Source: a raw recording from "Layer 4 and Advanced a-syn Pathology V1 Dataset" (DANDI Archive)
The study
Alpha-synuclein preformed fibrils, which seed Lewy-like aggregates, were injected into mouse primary visual cortex (V1). Neuronal calcium was then imaged in living mice, in layer 4 at 3-6 months and in another mouse line at a more advanced stage.

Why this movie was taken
It is one of many runs collected to follow V1 activity after injection. It shows live Scnn1a-Cre:GCaMP8s mouse 1001, 6 months after injection; the file does not say whether this mouse got fibrils or was a control. The run is labelled DG, read as drifting gratings; stimulus times are not stored. Two-photon imaging of one plane. GCaMP8s, targeted mainly to layer 4 excitatory neurons, brightens when they fire; it does not label aggregates. Left: fluorescence, fixed contrast. Right: same field, dF/F above each pixel's 30th percentile in this clip, 0% black to +120% white; fine speckle is noise, embossed edges are tissue motion. Imaged at 10 Hz, 4 raw frames averaged per movie frame (about 0.4 s); 150 frames, 0-59.6 s, an excerpt (raw frames 53-652 of 1500). Frames were rigidly aligned and smoothed; bleaching was not corrected. No scale recorded; the view may be rotated or mirrored.

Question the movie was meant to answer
Which labelled cells change in calcium signal during the run, when, how strongly, and are any changes shared between cells?

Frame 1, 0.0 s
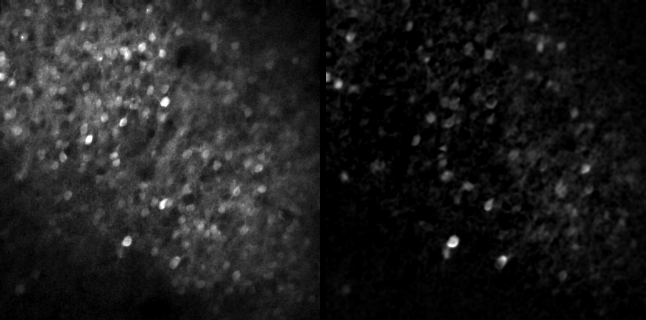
The labelled cells are mostly layer 4 excitatory neurons of mouse V1, packed as round somata in a haze of their own dendrites and axons, the neuropil. Dark gaps are probably blood vessels or unlabelled cells. Layer 4 is a main target of visual input from the thalamus; its neurons also excite one another and pass activity to other layers, while inhibitory cells, not labelled here, keep firing sparse. Spikes open voltage-gated calcium channels, and calcium bound to GCaMP8s brightens the soma, rising quickly and fading more slowly. Gratings should recruit the cells tuned to their orientation and direction, so the run tests who responds and whether neighbours respond together. Fibril-seeded pathology could alter that, but this mouse's treatment is unknown and aggregates are invisible.

At the start, activity is sparse. One neuron at the lower edge of the labelled band is far above its own baseline, with a weaker signal touching it that may be its process or a neighbour; a second nearby cell and one at the opposite margin are also raised, and scattered others are modestly so. These cells probably fired just before or during this frame. Several of the brightest somata show little dF/F, so their brightness more likely reflects strong expression or steadily high calcium than a fresh transient.

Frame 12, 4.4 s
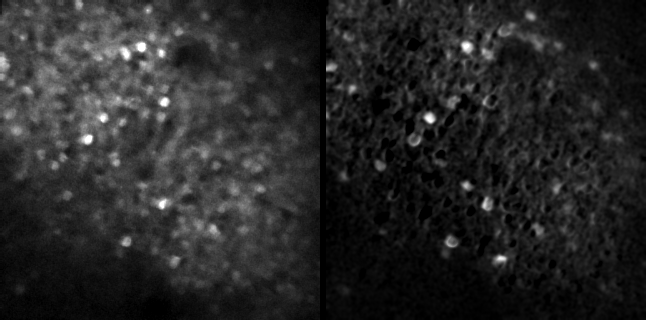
Activity stays sparse and cell-specific for the first 3.6 s, with neurons changing at different times rather than together. The bright lower-edge neuron dims slowly while its nearby companion climbs. GCaMP8s normally fades well within that time after a brief burst, so continued firing is likelier than the single earlier event I suggested, though a focus-dependent baseline could also hold dF/F up. In the middle of the band, one soma weakens, brightens from 2.4 s and nears the top of the scale by 4.0 s; a cell nearer the lower edge climbs between 1.6 and 3.6 s, and an upper-cluster neuron rises steadily from about +25% to over +100% by 4.0 s. The central soma and the upper-cluster neuron both peak before the image blurs, so calcium entry is likely in both. Their staggered timing fits differently tuned or independently driven cells, but no grating times are available to test that.

At 4.4 s the tissue moves sharply, perhaps because the mouse moved: many somata blur or become dark holes and rims in dF/F. Neuropil had begun to brighten slightly from 3.2 s, before the blur, so movement-linked arousal or network input may contribute, but the larger rise at 4.4 s cannot be separated from motion.

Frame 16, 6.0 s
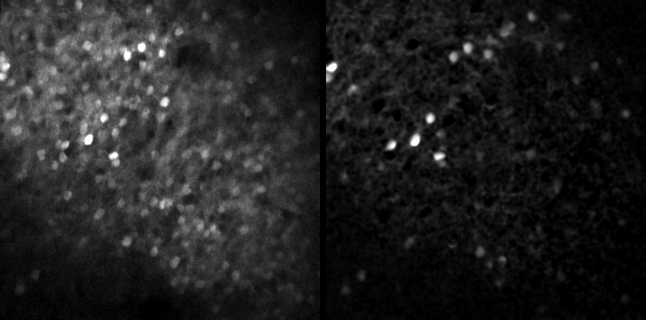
Activity now shifts to a small local group in the middle of the band, whose neurons join one after another over about a second. The central soma stays high as focus returns, which strengthens the case for real calcium entry. Its neighbour goes from a rim to a solid, strong signal at 4.8 s and is brighter by 5.2 s; two more nearby cells jump at 5.6 s and strengthen by 6.0 s, when the image is already fairly sharp. A neuron at the opposite margin also jumps, at 5.2 s, and several in the upper cluster stay raised. Shared thalamic drive or local excitation could produce this overlap, but without grating times neither can be tested.

Meanwhile the lower-edge cells fade. Continued firing may have stopped, letting calcium clear, but their decline accompanies refocusing, so depth may explain part of it. Somata regain most of their sharpness by 5.2 s, yet neuropil is still 8-9% above its usual level then and subsides more slowly. Tissue motion explains part of the rise, but some broad neuropil calcium probably outlasts it.

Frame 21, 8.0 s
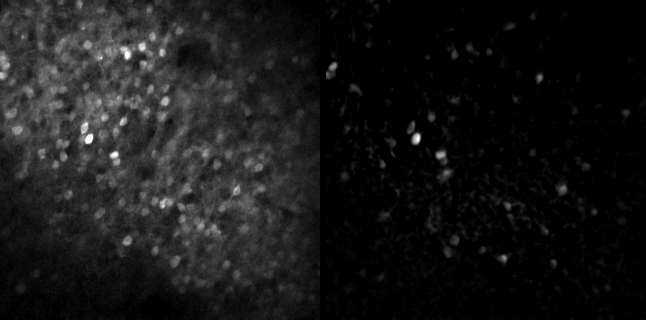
The local group in the middle of the band breaks up cell by cell. Its left-hand and upper members, the latter being the soma that led the group, fade from about 6.8 s and are weak by 8.0 s. The neuron that had first shown as a rim at 4.4 s, which I now call the central neuron, stays strong through 7.2 s, and its lower partner dims clearly only at the end. GCaMP8s clears quickly, so the central neuron probably kept firing after the others slowed. Neuropil and the upper-cluster cells fall over the same seconds, and the tissue jerks slightly near 7.2-7.6 s, so focus is part of this change; but neuropil keeps falling in sharp frames, so background activity is probably quietening too. Some of the earlier sequential rises may have come from cells entering the shifted plane.

A soma touching the central neuron, dark in dF/F at 6.4-6.8 s, appears by 7.6 s as a rim, more suggestive of refocusing than a clean transient. Farther toward the lower edge, a neuron with a tapered, process-like outline brightens from 7.6 s, a plausible new response. Activity remains sparse, with no shared population rise.

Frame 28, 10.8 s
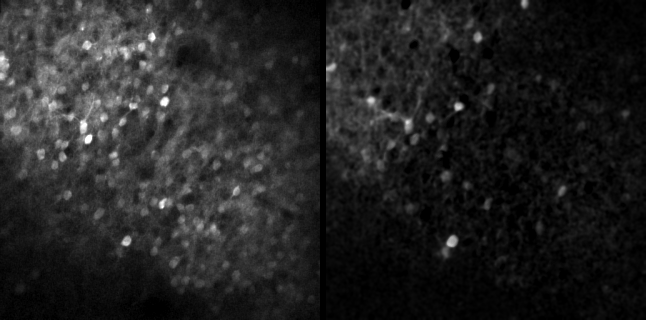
Activity falls to its quietest point of the clip at 8.4-9.2 s, when neuropil also dims, most around the densely labelled cells, and then restarts in different neurons. The central neuron and its lower partner keep fading, consistent with firing slowing and calcium being cleared. By 9.6 s the lower-edge neuron brightens again, with the weaker signal touching it, and a soma with a short process rises in the middle of the band. Both start while somata are sharp and neuropil is dark, so renewed spiking is likely, and both strengthen by 10.8 s. Shared drive is possible, but two cells are weak evidence for it.

From 10.4 s, branching processes, probably dendrites, appear to converge on the soma touching the central neuron. That soma and another near the far branches become compact and bright by 10.8 s, among about eight cells that rise together. Neuropil brightens by about 15% around these cells but only 3-5% on the far side of the band, and the image stays sharp. A local rise in dendritic and axonal calcium is therefore the likelier cause; GCaMP8 sensors report strong neuropil signals in V1 [PMC10060165]. A small sideways step of the tissue at the same moment means a slightly different plane cannot be excluded.

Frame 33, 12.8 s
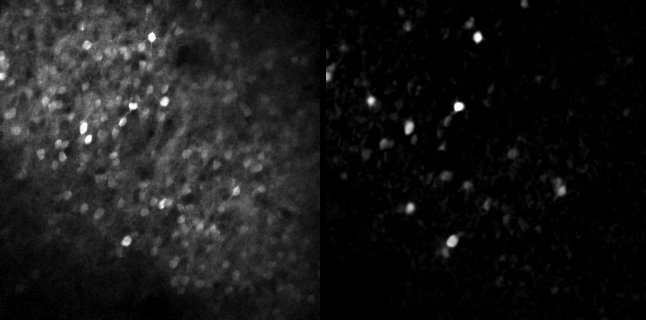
Several scattered neurons now brighten almost together, the clearest shared event so far. At 12.4 s calcium signals jump within one frame in the soma touching the central neuron, the soma at the far end of its branches, the mid-band soma with a short process, a neuron near the upper margin and another above the lower-edge cell, with four weaker cells joining; three of them had started by 12.0 s. Chance overlap of independently timed cells would rarely bring so many together, so a common input or mutual excitation is likely, though without grating times I cannot say which. Neuropil is falling at that moment and the image is sharp, so focus is unlikely to have created the jump. The mid-band and upper-margin neurons stay strong at 12.8 s, when neuropil turns dark.

The mid-band soma had dipped by 11.2-11.6 s, so this looks like a second burst. Its process, probably a dendrite, lights up at 12.4 s and fades first, perhaps because thin processes clear calcium quickly. The earlier dendrites fade by 11.6-12.0 s while their soma stays bright; faster clearance in thin branches or a slight change of plane would both fit. The lower-edge neuron remains high throughout; a pair at the opposite margin rises separately, by 11.6 s.

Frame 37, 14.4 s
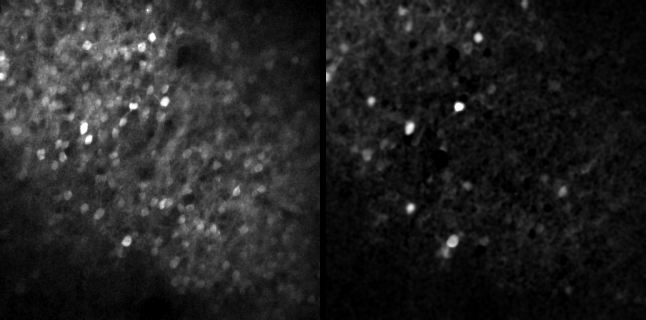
The neurons that brightened together at 12.0-12.4 s mostly keep a high calcium signal, and some of them now fire again together. GCaMP8s should fade noticeably within these two seconds after a brief burst, so continued firing is likely, strongest in the mid-band soma, which stays at the top of the dF/F scale. A maintained common input, such as one long grating, could do this, as could recurrent excitation.

The cells do not stay matched, however. The opposite-margin pair fades and the upper-margin neuron weakens by 14.4 s. The soma touching the central neuron, the soma at the far end of the branches and the one above the lower-edge cell all sink by 13.2-13.6 s, then jump by about 30 percentage points together at 14.0 s, with a further cell near the upper margin. This second joint rise comes before the neuropil reaches its high level at 14.4 s and in sharp frames, so it is probably real. The neuropil rise that follows probably includes calcium in local dendrites and axons. The dark hole then seen in the middle of the band is a pair of neurons already below their own baseline when neuropil was dark, so it marks quiet cells and need not mean a depth shift.

The mid-band cell's process weakens at 13.2 s and reappears by 13.6 s, so its visibility does not simply follow the soma. A soma nearer the lower edge rises modestly at 13.2-13.6 s, before the neuropil change, then fades, consistent with a brief separate response.

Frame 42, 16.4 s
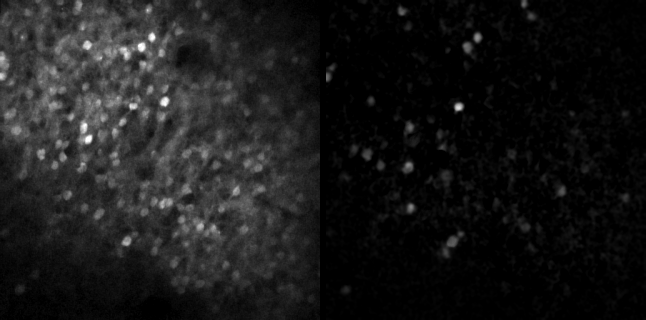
The shared event that began at 12.0-12.4 s now winds down cell by cell. The soma touching the central neuron and the one at the far end of the branches start fading by 14.8-15.2 s, while neuropil is still raised, so firing has probably slowed and calcium is being cleared; refocusing alone would not explain that. The neuron above the lower-edge cell also fades, and the lower-edge cell weakens mostly at 16.0-16.4 s, when the neuropil darkens and focus may contribute. The mid-band soma stays near the top of the scale until about 16.0 s and is still strongest at 16.4 s, so it probably fires longest. Such unequal endings suggest that any common drive is shaped by each cell's own tuning or inputs.

A neighbour of the upper-margin neuron goes from a faint rim to a solid signal by 15.2 s and outlasts the neuropil rise, making a real response plausible. At 16.4 s, another soma below the central neuron brightens within one frame against dark neuropil, probably fresh spiking.

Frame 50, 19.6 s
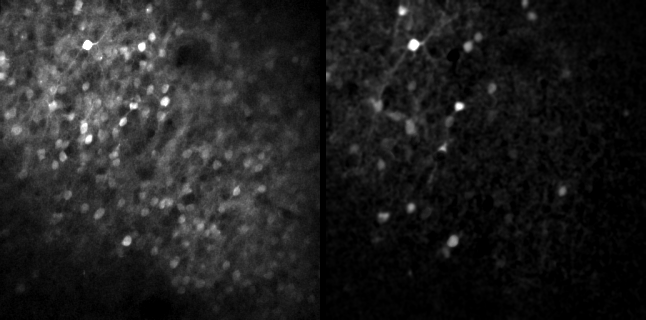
A new strong response begins in one neuron of the upper cluster, which showed almost no dF/F at 18.4 s, is bright by 19.2 s and reaches the top of the scale by 19.6 s. Processes, probably dendrites, light up around it, as expected if back-propagating spikes or synaptic input raise dendritic calcium during a burst. Neuropil brightens most on this side of the band while the image stays sharp, so local dendritic and axonal calcium probably contributes; one neighbouring soma becomes a dark hole, which leaves a small change of plane possible. The responding soma's steep, continuing rise favours real calcium entry. A branched soma lies along one of its processes; contact between them cannot be judged.

The mid-band soma recovers to the top of the scale by 17.6 s and stays there, so its firing probably resumed rather than ended. The lower-edge neuron also strengthens by 17.6-18.4 s. An upper-margin neuron rises at 18.4-19.2 s. The soma below the central neuron, which I read as freshly spiking at 16.4 s, dims by 16.8 s, making focus a likelier contributor.

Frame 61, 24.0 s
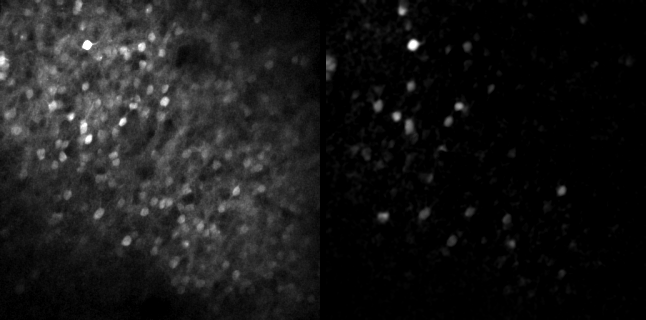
The upper-cluster neuron keeps a high calcium signal for over four seconds. It stays at the top of the dF/F scale, so continued firing is likely, but smaller changes would be hidden by the cap. Its long dendrites fade by 20.4 s with the neuropil, partly return at 21.2 s, and are gone at 24.0 s while the soma stays bright. The image keeps nearly the same plane through these seconds, so changing dendritic calcium is a plausible cause; slight focus changes, which thin branches would show first, remain possible.

Around it, other cells change on their own schedules. The soma adjoining the mid-band cell brightens at 21.2 s. Another, beside the branched soma, turns from a smear into a compact, strong signal by 23.2 s, when a small neuron above it also rises. Both outlast the neuropil, which is dark at 24.0 s, making real calcium entry likely. Meanwhile the mid-band soma finally drops between 23.2 and 24.0 s, and the lower-edge neuron, after recovering at 21.2 s, fades from 23.2 s. This turnover argues against one synchronous network event.

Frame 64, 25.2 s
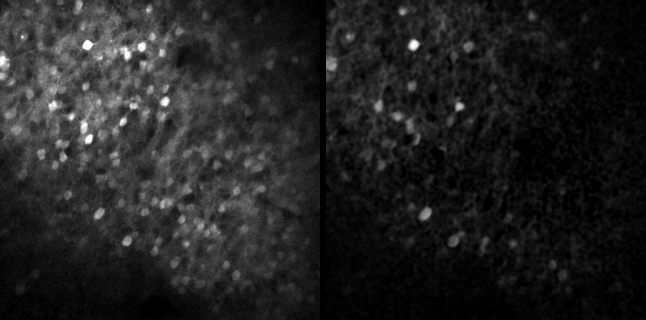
The upper-cluster neuron keeps its calcium near the top of the dF/F scale, now for more than five seconds, so it is probably still firing, while several other responses wind down. The soma beside the branched soma dims at 24.4 s, as do a few scattered cells in the lower half of the band. Neuropil is still dark then, so spiking has probably slowed and calcium is being cleared, although the image softens slightly at 24.4-24.8 s and focus may add to the losses. The mid-band soma reaches a low at 24.4 s, then climbs again by 25.2 s, probably a new burst.

Neuropil rises again by 25.2 s, when the image is sharp, so activity in processes probably contributes. One soma forms a dark hole with a bright crescent beside it, and the branched soma's process reappears without a matching jump in the soma; both still fit a small change of plane. Two neurons toward the lower edge brighten from 24.8 s and stay compact; renewed firing is plausible, but the timing leaves focus as an alternative. No shared population response is evident.

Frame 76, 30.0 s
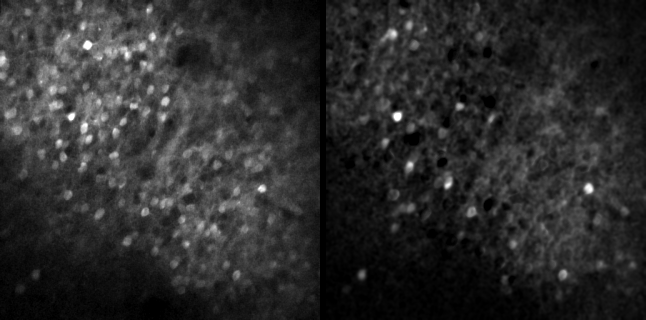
Activity passes between cells until about 29.2 s, when a movement and a broad neuropil rise interrupt it. The upper-cluster neuron leaves the top of the dF/F scale after 26.0 s and declines slowly, still near +60% at 29.2 s; its fade begins while neuropil is low, so its long firing has probably slowed. Meanwhile, the mid-band soma returns to the top of the scale by 26.0 s and stays strong through 29.2 s, and the soma beside the branched soma jumps at 27.6 s and stays near the top to 30.0 s.

Near the opposite margin, one soma peaks at 27.6 s and fades as its neighbour climbs, passing +100% by 30.0 s. This handover could reflect different tuning, but no grating times can test it.

Between 29.2 and 29.6 s about a dozen cells drop together as the image blurs, so movement explains much of that fall. By 30.0 s the image is sharp again, yet neuropil is brighter than at any other time in the clip, by 20-27% in much of the lower half of the band. Because the blur and the neuropil rise come apart in time, the rise probably includes widespread calcium in axons and dendrites, perhaps linked to movement or arousal, although a new plane may add to it. Similar coherence across the cortical surface is known for neuropil in superficial mouse V1 [PMC5519560]. The last soma's climb sits on this raised background, though it began earlier.

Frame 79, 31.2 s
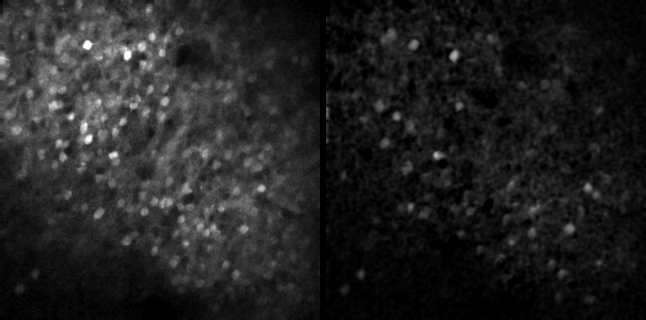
Most of the strong responses wind down during renewed tissue motion, and one upper-cluster neuron takes over. The opposite-margin soma that peaked at 30.0 s fades in steps, and the mid-band somata that were bright then fall over the same second. GCaMP8s can fade this fast once spiking slows, but the image blurs again at 30.4-30.8 s, with embossed edges showing sideways motion, while neuropil dims only gradually. Calcium clearance and refocusing therefore cannot be separated.

The better evidence for fresh firing is in the upper cluster, where a soma that was a dark hole at 30.0 s climbs steadily to about +70% by 31.2 s, through the blur and after it. Refocusing explains the hole disappearing; the overshoot makes added calcium entry likely. The mid-band soma above the quiet gap also rises over the same frames. A soma below the opposite-margin cell, toward the lower edge, stands out only weakly from bright neuropil at 30.4 s, is compact and bright at 30.8 s and falls back at 31.2 s; a brief response is possible, but its peak lies in a blurred frame. Shared drive among these separated cells is possible but weakly supported.

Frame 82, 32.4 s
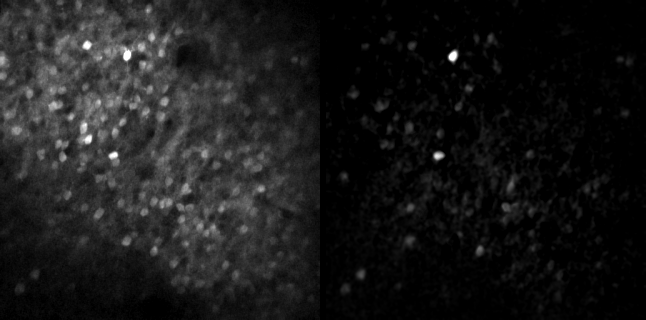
Activity narrows to two strongly responding neurons as most others fall quiet. The upper-cluster soma, already raised at 31.2 s, climbs to the top of the dF/F scale by 31.6-32.0 s and stays there at 32.4 s while the surrounding neuropil goes dark. Refocusing alone should not single out one cell this way, so sustained spiking and calcium entry are likely. A mid-band soma also stays strong and brightens slightly after the dark hole beside it disappears. Their overlap could reflect similar tuning or shared drive, but two cells cannot establish either.

The soma toward the lower edge that I read as freshly firing at 30.8 s fades by 31.6 s and is nearly gone by 32.4 s, as does its opposite-margin neighbour. Calcium clearance after a short burst fits, but the falling neuropil and textured edges at 31.6 s keep focus in play, weakening that reading. Elsewhere, a lower-edge soma rises modestly by 32.0 s and persists, possibly a separate, weaker response.

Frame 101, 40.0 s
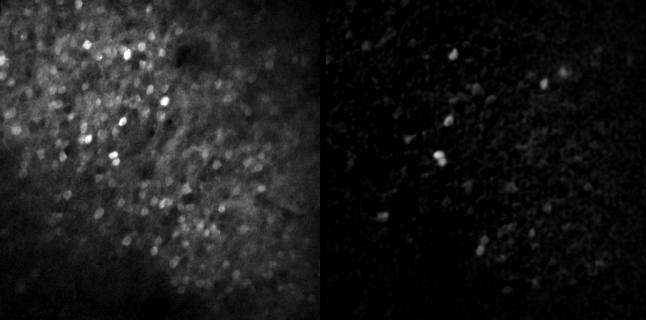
Firing probably continues in a few neurons, and one brief shared response interrupts otherwise staggered activity. The upper-cluster soma stays at the top of the dF/F scale through 34.8 s, then declines slowly to about +50% at 40.0 s. GCaMP8s clears faster than that, so its spiking probably tapers rather than stops. A lower-band soma peaks near 34.8 s and fades over several seconds.

At 36.8 s about ten scattered cells, most of them weak, jump within one frame as neuropil brightens and some processes light up; half have largely faded by 37.2 s, and few stay up. The frame is sharp without embossed edges, so a brief common input is likelier than motion, though small focus changes remain possible.

The mid-band soma stays raised but fluctuates, and the soma touching it brightens by 36.0 s, weakens again at 37.2-37.6 s, then rises so that both are strong at 38.4-40.0 s. A second touching pair forms at the lower edge by 37.6 s but weakens by 40.0 s. Such neighbours could share input or excite each other; in other work, tuning in mouse V1 is very diverse locally, with only weak clustering of similar cells [PMC4974656]. By 40.0 s a soma above the mid-band pair has risen, and two near the opposite margin brighten amid raised neuropil, leaving focus possible. Rims at 33.6 s are probably motion.

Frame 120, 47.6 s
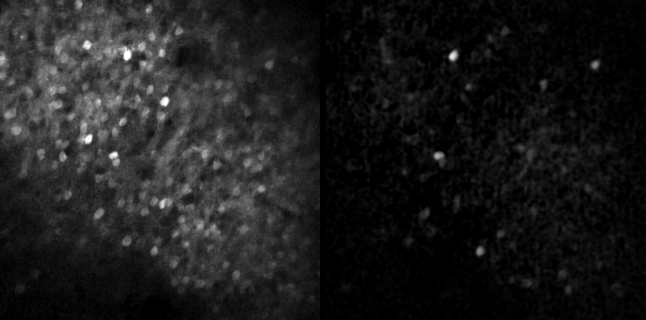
A few neurons keep firing for long stretches while others join briefly. The upper-cluster soma, which I described as tapering, is bright again from 40.4 s and stays so at 41.2 s with neuropil dark, so its spiking probably resumed; it dips at 44.0-44.8 s and returns near the top of the dF/F scale by 46.4 s. Repeated bursts fit renewed drive, though no grating times can test that. Many small signals appear at 40.4 s with embossed edges, so most of those are probably sideways motion.

The touching mid-band neurons first weaken together, to about a third above baseline at 41.6 s, and recover by 42.4 s; they then separate, one staying raised while its partner weakens from 44.0 s. The soma above them fades by 41.2 s and is almost gone by 44.0 s, probably as calcium clears. A lower-band neuron peaks near 42.4 s and is faint by 44.0 s, a cleaner brief response because neuropil stays dark.

At 45.2 s, crescent and embossed edges suggest another sideways shift as neuropil rises. A neuron beyond the opposite-margin pair nears +105% by 45.6 s, holds until 46.4 s, then dims, as does much of the lower-edge pair. The image is sharp from 45.6 s, so calcium changes are likely in both.

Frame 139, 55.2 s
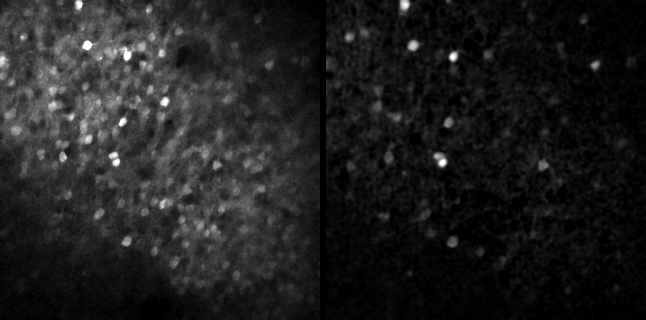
Firing spreads from a few persistent neurons to a wider scattered group, the broadest lasting recruitment since 12.0-12.4 s. Between 52.8 and 54.0 s, the soma above the touching mid-band pair, an upper-margin neuron, a soma near the lower edge and several weaker cells brighten, not in one frame but over about a second. Shared drive or recurrent excitation could link them. Neuropil is only locally raised around the upper cluster and the image is sharp by 53.2 s, so calcium entry is likely in the strongest ones. Most remain raised at 55.2 s, some more weakly.

Before this, the upper-cluster neuron that fired for several seconds from 19.6 s returns: it is near baseline at 50.0 s, strong by 51.2 s and at the top of the scale by 51.6 s, its process visible, and it stays strong in dark neuropil at 52.4-52.8 s, so it is probably spiking again. Its persistently active neighbour stays raised but dips at 52.4 s before recovering with the group. The neuron beyond the opposite-margin pair also fires a second time, peaking at 50.0 s. Within the touching pair, the previously weak partner becomes the stronger by 50.0 s, showing that adjacent neurons can change on separate schedules. Another lower-edge cell fades by 50.0-51.2 s, probably as firing slows.

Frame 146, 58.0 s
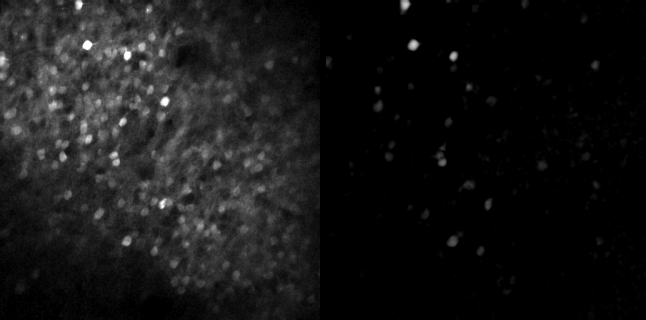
The wider group recruited at 52.8-54.0 s now winds down, leaving the persistent upper-cluster neurons dominant. The soma above the touching mid-band pair peaks at 55.6 s, then falls by 56.0 s and is weak by 58.0 s, as is a soma farther across the band that peaked in the same frame. Neuropil drops at 56.0 s too, but neither cell recovers when it rises again at 56.4 s, so slowed firing and calcium clearance are likelier than focus alone. The touching pair fades over the same period, more gradually. Their overlapping decline fits the end of a common drive, but no grating times can test that.

The two upper-cluster neurons and the upper-margin cell stay strong, so they probably keep spiking. Both upper-cluster cells dip at 56.0 s and brighten together by 56.4-56.8 s, which could reflect shared input, and one is weakening by 58.0 s. A soma on the other side of the pair appears at 56.4 s, peaks at 56.8-57.2 s as neuropil falls, and is nearly gone by 58.0 s, a plausible brief burst. The lower-edge neuron dips at 56.0 s and recovers by 57.6 s, with focus possibly contributing.

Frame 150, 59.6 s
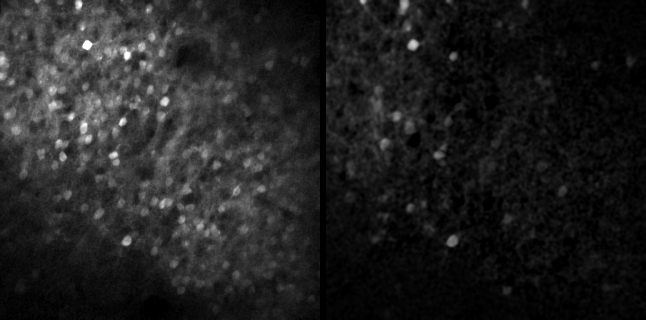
The clip ends with a few neurons still holding high calcium while neuropil brightens around the upper cluster. One upper-cluster neuron and the lower-edge neuron barely change while neuropil rises from 58.4 s, so they probably keep spiking. The other persistent upper-cluster neuron fades in steps, probably as its firing slows.

The neuropil rise is strongest around the upper cluster, about 10% by 59.6 s, and only 2-4% on the far side of the band, with somata staying sharp. Processes appear to radiate through it. Local dendritic and axonal calcium is therefore likelier than a change of plane. The dark hole that opens there is the former central neuron, already well below its own baseline at 58.0 s while neuropil was dark; it stands out because its surroundings brighten. In the touching mid-band pair the roles swap again: one dims by 58.8 s and its neighbour brightens by 59.2 s, fitting separate firing. A soma above the lower-edge cell jumps at 58.8 s, and two others become compact and brighter at 59.2-59.6 s, possibly fresh responses, but the clip stops before they can outlast the neuropil.

Across the minute, sparse, staggered firing dominates, with a few partly shared episodes. Without grating times or treatment identity, neither tuning nor pathology can be inferred.

